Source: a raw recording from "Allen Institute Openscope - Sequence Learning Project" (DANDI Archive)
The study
Head-fixed mice on a running wheel passively watch three 2 s greyscale natural movie clips (A, B, C) while a multi-plane two-photon microscope images four visual cortical areas at two depths each. It asks whether cortical neurons come to predict a learned sequence, and whether this is common to several areas.

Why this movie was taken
It is one of many recordings, not chosen for what it shows: a training-session excerpt, repeats 81-91 of 500 of A-B-C, 8 min in, with one earlier training session on record. Awake male mouse 686381, 123 days, Cux2-CreERT2;Camk2a-tTA;Ai93(TITL-GCaMP6f); lateromedial visual cortex (LM), 167 µm deep. GCaMP6f in upper-layer excitatory neurons brightens when a cell fires. Left: fluorescence, fixed contrast. Right: same field as dF/F against each pixel's median in the clip, black 0% to white +40%; flickering speckle is noise. 142 frames over 59.32 s (about 0.42 s each, 4 raw frames averaged); pixels 1.21 µm. Clips run back to back: A at -1.2 s, B 0.8, C 2.8, A 4.8, and so on, about 6 s per cycle. Recorded running speed is 0-1 cm/s. Motion-corrected, cropped, shrunk and smoothed; brief events are blurred, and steady activity is hidden on the right.

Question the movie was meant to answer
Which cells, if any, change brightness during the repeated sequence, when, and is there any consistent relation to the clips?

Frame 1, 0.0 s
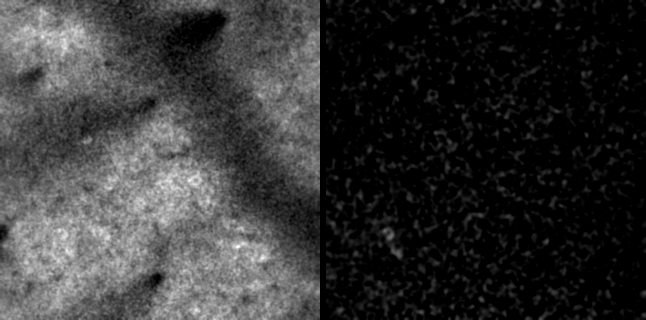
This is layer 2/3 of the lateromedial visual area, a higher area that receives much of its input from primary visual cortex. Its excitatory neurons carry GCaMP6f in the cytoplasm, largely excluded from the nucleus, so some somata stand out as faint rings within a glow of densely labelled dendrites and axons. Blood vessels carry no indicator; the dark spots and short streaks are probably vessels crossing this plane, and the broad dim bands are probably shadows of larger vessels nearer the surface.

When such a neuron fires, calcium enters through voltage-gated channels and the indicator brightens within tens to hundreds of milliseconds, then fades over roughly a second as calcium is cleared. In other work, upper-layer neurons respond sparsely to natural movies, often at particular moments. The experiment asks whether familiarity with A-B-C adds sequence-related firing; that needs responses that recur across cycles.

The mouse is nearly still, about 1.2 s into clip A, and the network is mostly quiet. One soma-sized ring and an elongated patch just beside it rise modestly above their medians, against noise elsewhere. The ring is probably a weakly active neuron or one whose calcium is still decaying; the patch could be a second cell or neurite. One moment cannot link either to clip A.

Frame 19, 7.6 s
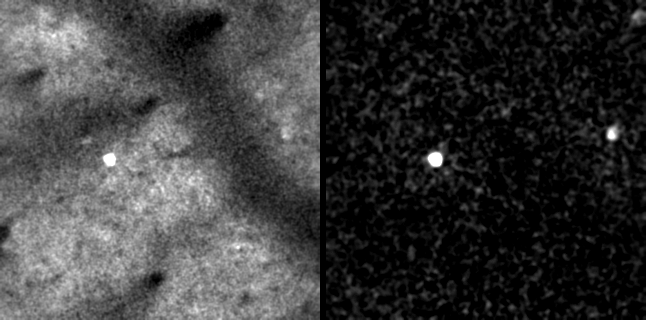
Layer 2/3 firing already follows the clip cycle: one cycle on, many of the same neurons fire again at matching moments. The clearest, a soma beside the central vessel shadow, bursts 0.5 s into clip B, is back at baseline by late B, stays quiet through C and A, and fires again 0.3-0.8 s into the next B. Its rise, at least 60%, exceeds the +40% display limit, so calcium was cleared and new spikes followed.

A soma across the large vessel shadow joins it in both B clips. Another, far from both, bursts late in A in both cycles, starting about 1.5 s into the second A, before B begins. The weak ring brightens again 1.1-1.5 s into A and the patch beside it at 0.7-1.1 s. Their different timing makes them probably separate structures. A soma just after A begins, one early in C and a very strong one late in C have had only one opportunity so far.

The mouse is nearly still, so running is an unlikely driver. Two cycles suggest clip locking. Because B always follows A, a response to B's images and a learned sequence signal would look alike here.

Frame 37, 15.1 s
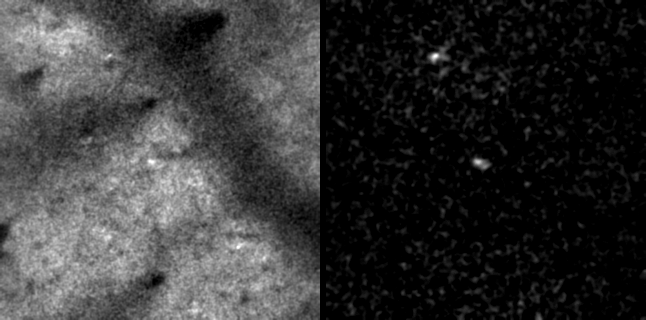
The same layer 2/3 neurons fire in the same order for another cycle, so the handover between cells is repeating. The soma beside the central vessel shadow fires in a third consecutive clip B, from about 0.2 s in. Its brightness had returned to baseline within about 1.2 s of the previous peak, so this needs new spikes. The cell across the large vessel shadow again rises about 35% with it, as strongly as before.

Other cells return at their own moments. The strong late-C soma bursts 1.3 s into C, as in the previous C, and another cell repeats early in C. In A, one soma fires within about 0.2 s of onset, a second brightens at 0.5-1.0 s, two more at about 1.4 s, and the late-A soma at 1.8 s, carrying its calcium into B. Two weaker somata or neurites near 0.3 s into C also brightened at the start of the last C.

This resembles sparse tuning to successive images, with each cell driven by a short part of the clips. With the order fixed, the clips' visual content explains these recurring responses as well as prediction does.

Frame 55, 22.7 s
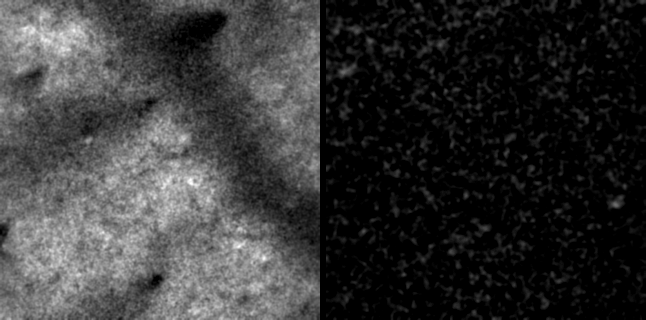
Most layer 2/3 neurons keep their place in the clip cycle, but the B-responsive soma largely drops out. It reaches only about 13% at 0.1 s into this B, against 60% or more in the three before, and is at baseline by 0.5 s. The cell across the large vessel shadow stays near baseline too, although another B cell at the field's edge still responds. The failure is therefore cell-specific rather than a loss of drive to the whole network.

The late-C soma far from the large vessel shadow fires at 1.2-1.6 s into C, and again at 1.1-1.5 s into the next C, clearing its calcium by 1.9 s. That makes four consecutive C clips. It also fires about 1.4 s into the B between, together with a close neighbour, more strongly than in earlier B clips, so it probably responds to features of both clips. A weak soma within the large vessel shadow has brightened late in every C.

In A, the early-A soma and then the late-A soma fire as before. A change in gain or in where the mouse is looking could cause the missing B response; this movie does not record gaze.

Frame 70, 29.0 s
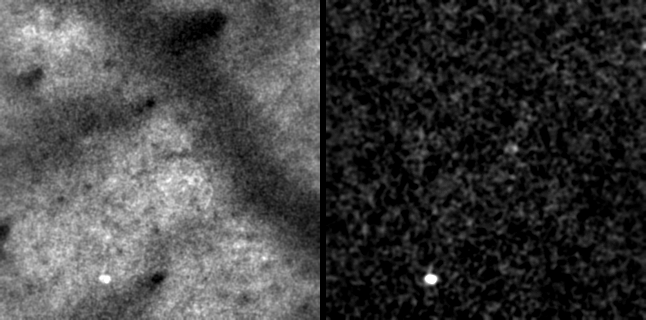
Layer 2/3 neurons repeat the cycle's firing order, with one clear silence. At A's onset the early-A soma fires; 0.7 s in, a near-side soma and a ring-shaped soma across the large vessel shadow brighten, the ring more strongly than in earlier A clips. Cells active at about 1.2 s and then the late-A soma follow, and all fade by early B.

The B-responsive soma then stays at baseline throughout this B, so it misses a second repeat. The cell across the vessel does respond, so B still drives the network. At 1.3-1.7 s into B, the late-C soma and its neighbour are bright together, the same pair as in the previous B and stronger again. They may share visual input, or one may help excite the other.

The late-C soma bursts in C too, for the fifth time running, and is still bright 1.8 s in. Now, 0.2 s into A, the early-A soma exceeds the display limit, and a short process above it is probably a dendrite. It was dark 0.4 s earlier, so firing began within a few tenths of a second of the C-to-A change. That timing suits a response to A's first images, though anticipation is not excluded.

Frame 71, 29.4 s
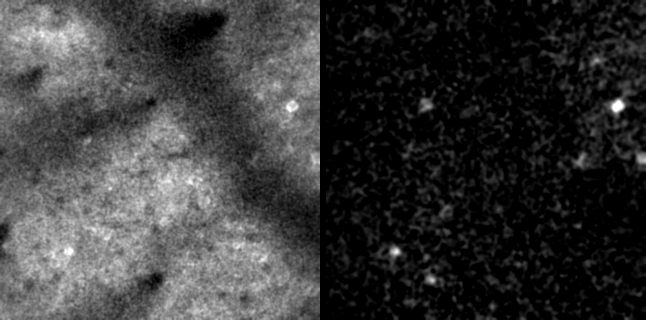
Activity passes to a different group of layer 2/3 neurons within about 0.4 s, early in clip A. The soma that exceeded the display limit at 0.2 s falls from about 53% to 18% above baseline by 0.6 s, so its spiking had probably stopped or slowed sharply and calcium was being cleared. That quick fall fits a brief burst confined to the start of A.

Across the large vessel shadow, a ring-shaped soma goes from baseline to about 40%, its shape expected for indicator kept out of the nucleus. A near-side neighbour of the fading soma also brightens to about 22%, with weaker signals elsewhere. Faint diffuse brightening around the ring may be nearby neurites or its own out-of-focus light.

Both newcomers occupy the same positions as cells that brightened 0.5-1.0 s into each earlier A, the ring weakly at first (about 10-15%) and strongly in the last A and this one. The handover is therefore a recurring part of the clip's response. Successive images in A explain it without prediction; the ring's growth shows that response size can change while its timing holds.

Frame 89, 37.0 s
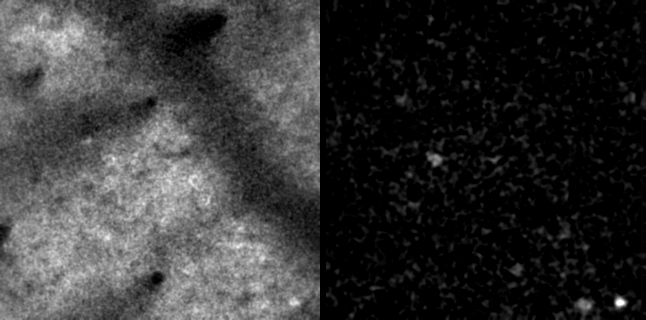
The B-responsive soma beside the central vessel shadow fires again after two missed repeats, passing 60% about 0.2-0.6 s into clip B and fading to about 28% by 1.0 s. As the next B starts it is rising once more. Its silence was therefore temporary, and it returns at its old moment in the clip. A small signal close beside it at 0.6 s may be a neighbouring neurite.

In A, the early-A soma, then the ring-shaped soma across the large vessel shadow and its near-side partner, repeat their handover in the next A. The late-A soma, far from them, passes the display limit in both A clips, for the seventh time in seven. It starts to rise by 1.5 s into A in the first of these, so B's onset cannot trigger it; late A images explain it, and anticipation of B cannot be excluded.

In C, the cell that usually fires near 0.6 s is silent, so early C is unusually quiet. The late-C soma still bursts at 1.1 s. An oblique, diffuse streak, probably a dendrite, follows it, where a fainter signal appeared late in earlier C clips.

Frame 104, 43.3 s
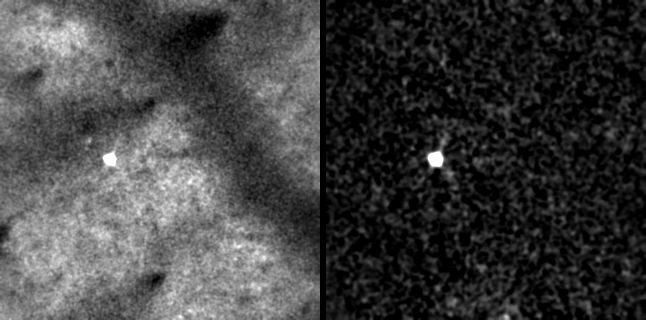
The layer 2/3 neuron beside the central vessel shadow fires in two more B clips, making three in a row since it recovered. It passes 60% about 0.5 s into one B, is dark through C and A, then passes 60% again 0.5 s into the next B. Calcium had cleared, so the second peak needs new spikes. Both peaks saturate the recording's display range, so their sizes cannot be ranked. Faint extensions from the soma are probably proximal dendrites filling with calcium.

The rest of the sequence holds as well. A cell active early in C returns after its one silent cycle. The late-C soma bursts 1.0-1.4 s into C, for the seventh consecutive time. In A, the early-A soma fires strongly at 0.3 s. The ring-shaped soma and its near-side partner peak at 0.7 s, two further cells brighten at 1.1 s, and the late-A soma at 1.5 s, its calcium nearly gone 0.5 s into B.

Activity is therefore regular, with each cell keeping its moment while its strength varies. B's images still explain the B response without prediction.

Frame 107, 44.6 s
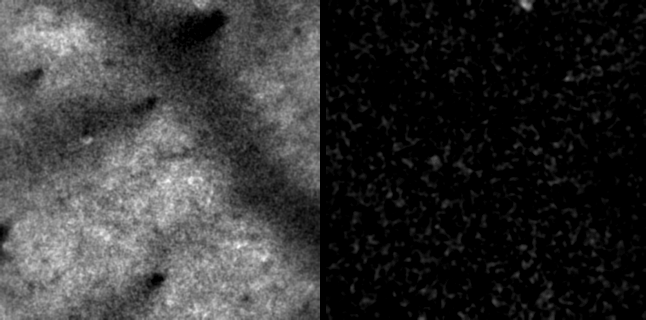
The B-responsive soma beside the central vessel shadow is ending its burst and clearing calcium. It still exceeds the display limit 0.9 s into B, is only about 16% above baseline 0.4 s later, and under 10% by 1.7 s. Its spiking therefore probably stopped or slowed sharply in the first half of B, as in its other B bursts. The faint extensions fade while the soma is still bright, but they were so close to the noise that this says little about dendritic calcium.

The soma across the large vessel shadow brightens 0.9 s into B, at the position and moment of its earlier B responses. Small signals at the field's edges that also belong to middle and late B come and go; one persists into late B.

By late B, the whole field sits slightly below its median. A dip near the B-to-C change has appeared in earlier cycles too, so a chance focus shift is unlikely. Diffuse activity in dendrites and axons may fall as the images change, or clip-dependent light from the screen may reach the detector. None of this separates a response to B's images from prediction.

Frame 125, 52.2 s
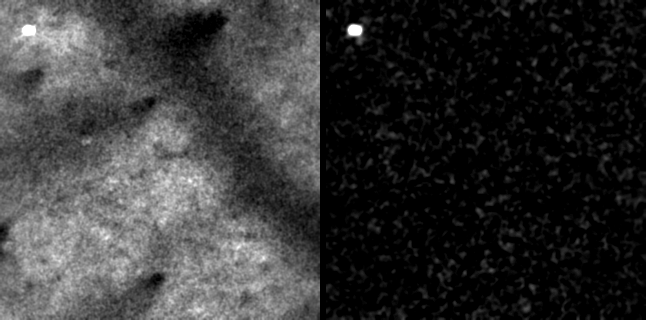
Layer 2/3 neurons return to activity at matching points in the clip cycle yet again. The late-C soma far from the large vessel shadow fires very strongly 0.9-1.3 s into C, is dark or nearly so in A and B, then far exceeds the display limit again 1.2 s into the next C. Calcium had cleared, so this needs a fresh burst. The same cell, recognised by position, has now fired in all nine C clips, the most reliable clip-related response here.

The B-responsive soma beside the central vessel shadow fires in a fourth consecutive B, but reaches only about 32%, half its recent peak or less. The soma across the large vessel shadow is bright with it at about 30%, so B's drive had not weakened for every cell. Both are at baseline as C begins.

In A, the early-A soma fires at 0.2 s, the ring-shaped soma reaches its largest response so far at 0.6 s, and the late-A soma fires at 1.4-1.8 s. Each cell thus keeps its own moment while strengths change independently, which argues against one shared change in arousal. With the order fixed, tuning to the images still explains it without prediction.

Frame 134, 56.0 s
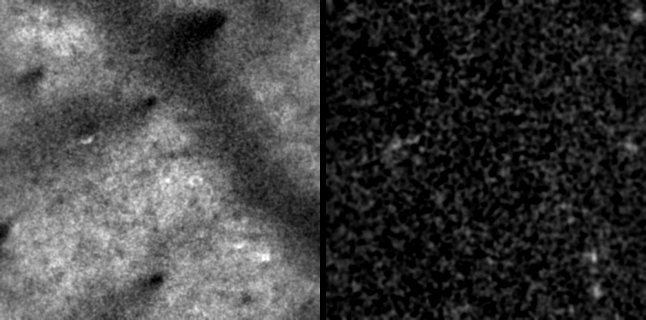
Early clip A recruits layer 2/3 neurons in the order seen in every earlier A. The early-A soma far exceeds the display limit as A begins and is near baseline by 0.5 s, so it probably fired a brief burst. By then the ring-shaped soma across the large vessel shadow and a cell near the first are bright, and the ring is weaker at 0.9 s. Two further cells brighten by 1.3 s. The first soma has fired at the start of all nine A clips whose onset was recorded. The ring has followed it each time, weakly in the early cycles and strongly later.

At 1.7 s into A, the late-A soma fires, alongside a second strong soma with a weaker companion. All are near baseline by 0.6 s into B.

B itself draws weak signals. The B-responsive soma reaches only about 14% at 0.6 s, and the cell across the large vessel shadow about 9%. After full bursts two cycles back and half that in the last B, the response has shrunk stepwise while A's responses have not. Such fading fits adaptation or a change of gaze acting on some inputs, and does not require prediction.

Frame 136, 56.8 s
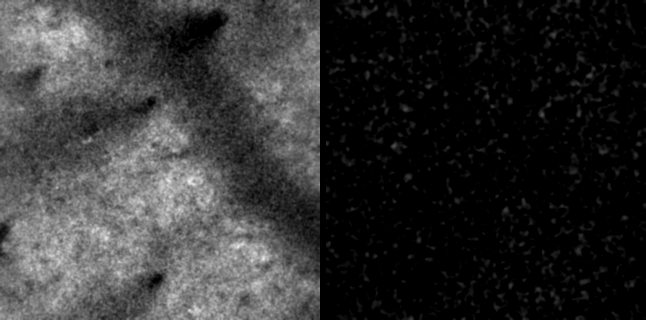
Layer 2/3 activity peaks briefly in a few cells late in B, then falls nearly silent as the clip gives way to C. At 1.4 s into B, a soma in the dim band of a vessel shadow brightens to about 27%, where a weak, elongated signal lay 0.4 s earlier. It has risen weakly, by about 10%, late in most earlier B clips, so this is a stronger version of a recurring response. Far from it, a cell or process that has also brightened late in earlier B clips returns beside a more diffuse patch, while the pair of small signals from 1.0 s fades.

By the B-to-C change, all are near baseline, so their spiking had probably stopped. The whole field has also dropped about 2% below its median, as it tends to near this change. Because the dip follows the clip, less diffuse dendritic and axonal activity, or stray light varying with the screen, explains it better than a chance focus shift.

No neuron in this plane visibly anticipates C here, although brief or weak firing could be missed.

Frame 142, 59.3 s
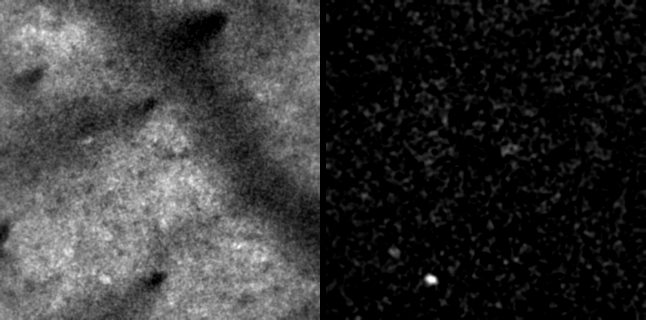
A layer 2/3 neuron far from the large vessel shadow bursts late in C, completing the clearest pattern of the recording. It is dark 0.7 s into C, far exceeds the display limit at 1.1 and 1.5 s, and has faded to about half its capped brightness or less as A begins. The same cell has fired at this point in all ten C clips. It saturates the display each time, so its bursts cannot be ranked by strength.

The regular C cells fire around it: one at the field's edge at 0.7 s into C, then the soma across the large vessel shadow at 1.5 s, with diffuse patches that are probably dendrites.

At the change to A, the early-A soma brightens and stays bright 0.4 s later, when its weaker neighbour joins. It was dark 1.5 s into C, so firing began close to the transition, as in every cycle. Each frame averages about 0.4 s, which is too coarse to tell a fast response to A's first images from slight anticipation. The excerpt therefore supports reliable clip-locked firing of variable strength, but cannot separate image tuning from learned prediction.

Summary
Layer 2/3 excitatory neurons in LM fire sparsely but very regularly: a different small group is active at each moment of A-B-C, and the same cells return about 6 s later, while the mouse stays nearly still. Cells burst, calcium enters, GCaMP6f brightens, and brightness falls within about a second.

Within each A, one soma fires at onset (4.8-5.0 s, then every cycle to 58.9-59.3 s). A ring-shaped soma across the large vessel shadow and a near-side partner follow at 0.5-0.9 s, two more cells near 1.3 s, and a late-A soma from about 1.5 s. A soma beside the central vessel shadow fires 0.2-1.1 s into B, strongly in seven of ten B clips. Several cells fire early in C, and another soma bursts 0.9-1.7 s into every C. Strength varies from cycle to cycle much more than timing. In V1, natural movies likewise evoke sparse episodes of stable timing and variable gain, there across weeks [PMC8397750].

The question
Largely answered for this field. Many cells change brightness, and most do so at a fixed point in the clips. In active spots, position in the 6 s cycle explains about 60% of the brightness variance, against 9% (at most 19%) when each cycle is shifted at random. The early-A, late-A and late-C somata respond in ten of ten repeats. The B soma exceeds 25% in seven (first at 1.3 s), is weak near 18.9 and 55.5 s, and is absent at 25-27 s.

Because the order never changes here, this excerpt cannot separate image tuning from learned prediction. Another recording from this mouse helps. Four days earlier, in the same LM region but 20 µm deeper, clips in random order evoked population patterns that matched for the same clip even after different predecessors (mean correlation 0.54), but not between clips (-0.07). Fixed order is thus not needed for clip-locked firing, although those were mostly other cells and a contribution of prediction is not excluded. Area AM of this mouse also follows the cycle, more weakly in its excerpt (36% of variance); one short excerpt per area does not establish a general rule. Elsewhere, most V1 and AM-PM neurons are tuned to a movie, also in still mice, and visual selectivity largely survives scrambling [PMC10619982].

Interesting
1. *Ordered early-A handover.* The onset soma's calcium falls as the ring-shaped soma's rises, about 0.2-0.8 s apart in all nine complete A clips. The ring grows from 9-16% in the first three to 24-51% afterwards. The two probably prefer successive images, with local circuits as an alternative. Confidence in the order is high, in the cause low. Present A alone and scrambled, and follow the ring's size across all 500 repeats.

2. *Independent changes in gain.* The B soma fades, recovers by 31 s and fades again after 44 s, while early-A and late-A cells keep firing. The late-C soma also has a weaker response late in B that rises from 5-16% to 23% by 26 s and then nearly vanishes, together with its neighbour's (correlation 0.86 over ten B clips). It still passes the display limit in every C, which hides changes there. One shared arousal level would not easily do this; gaze, adaptation or changing inputs could. Relate each response to eye position and pupil size.

3. *Clip-locked dimming.* The field's diffuse brightness changes by 1-2% with the clips, including a dip near the B-to-C change. Its recurrence argues against chance focus shifts. Dendritic and axonal activity, or screen light reaching the detector, could cause it; dim vessel shadows vary too, and the measurements do not decide. Record with the laser off and with a calcium-insensitive fluorophore.

